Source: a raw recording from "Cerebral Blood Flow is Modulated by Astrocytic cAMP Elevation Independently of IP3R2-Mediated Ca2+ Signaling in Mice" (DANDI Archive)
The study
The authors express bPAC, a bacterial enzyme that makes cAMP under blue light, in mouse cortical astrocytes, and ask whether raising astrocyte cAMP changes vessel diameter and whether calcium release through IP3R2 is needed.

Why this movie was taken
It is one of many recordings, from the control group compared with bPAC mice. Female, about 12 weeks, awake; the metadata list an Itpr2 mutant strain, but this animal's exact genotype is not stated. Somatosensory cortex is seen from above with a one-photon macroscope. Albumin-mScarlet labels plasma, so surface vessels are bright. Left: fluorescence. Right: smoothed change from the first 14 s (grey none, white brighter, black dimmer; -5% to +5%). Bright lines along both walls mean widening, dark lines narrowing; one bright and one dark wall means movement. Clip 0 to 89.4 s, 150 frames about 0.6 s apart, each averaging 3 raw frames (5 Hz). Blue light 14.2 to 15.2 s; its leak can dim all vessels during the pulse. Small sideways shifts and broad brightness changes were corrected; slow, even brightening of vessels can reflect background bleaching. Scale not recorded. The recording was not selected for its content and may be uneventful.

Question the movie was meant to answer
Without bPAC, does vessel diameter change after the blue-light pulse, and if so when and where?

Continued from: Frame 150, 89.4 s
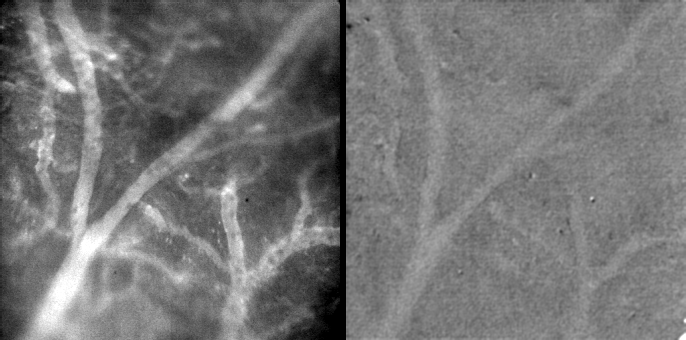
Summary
Surface arteries set cortical inflow through smooth-muscle tone, influenced by neurons, endothelium, arousal and astrocytes; veins mostly follow pressure and flow. In this awake control mouse, plasma albumin outlines two joined trunks and a separate short upright tree. Before the light, the trunks fluctuate by only about 2 to 3%. During the pulse, brief broad dimming fits light leak, and the brain shifts slightly at its end. By 16.2 s both trunks are widening. They peak at about 17.4 s, when the upright trunk is about 14 to 16% wider than just before the pulse, the lower diagonal trunk about 9% and the vessel they meet about 8%. Roughly half is lost by 21.0 to 21.6 s, about a third remains at 22.2 to 23.4 s, and the trunks are back at rest by about 25 s. The short upright tree does not widen. Afterwards the trunks stay near resting diameter to 89.4 s, with no undershoot: the upright trunk's one-sided dark wall mark was already present before the light. Lumens brighten evenly but with reversals, probably from slow bleaching plus focus changes. The fast, large dilation suggests arteries, but vessel type is not proven.

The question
Yes, in this control animal the joined trunks widen after the pulse, briefly and locally. Widening is clear 2 s after light onset, peaks at about 3 s and ends by about 11 s. The 16.8 to 18.6 s frames show it best, with bright lines on both walls of the upright and lower diagonal trunks; the far diagonal trunk changes little and the short upright tree does not respond. No sustained later change follows. Two other control recordings, one from this mouse and one from another, show similar brief dilation of a smooth vessel of about 12 to 18%, while a broad vessel nearby does not change; a third, also from this mouse, shows little. That makes chance alone less likely, but without a trial lacking light, arousal and a direct light effect cannot be separated, and each recording is one trial.

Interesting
1. The joined trunks widen while the short upright tree does not. They are probably arteries beside a vein: in anesthetized mice without light-sensitive proteins, blue light relaxes arteriolar muscle and dilates surface arterioles but not veins in the same field (PMC5290324). The difference is clear; its cause is not. Flow direction, a smooth-muscle reporter and repeated trials with sham light and locomotion tracking would test this.

2. Small branches entering the confluence brighten repeatedly, often within 0.6 s, before the light as well as after it. After the main dilation, brighter branches tend to coincide with slightly wider trunks, while brightness does not follow sideways brain position. Brief pressure-driven filling is therefore a real alternative to focus change; confidence is low, since depth was not tracked. Fast volumetric imaging with motion and pressure recording could separate them.

3. Bright grains persist along one narrow vessel. Perivascular macrophages may have taken up labelled albumin, though trapped label or wall structure could look similar; this is a guess. CD206 staining and high-resolution imaging would test it.

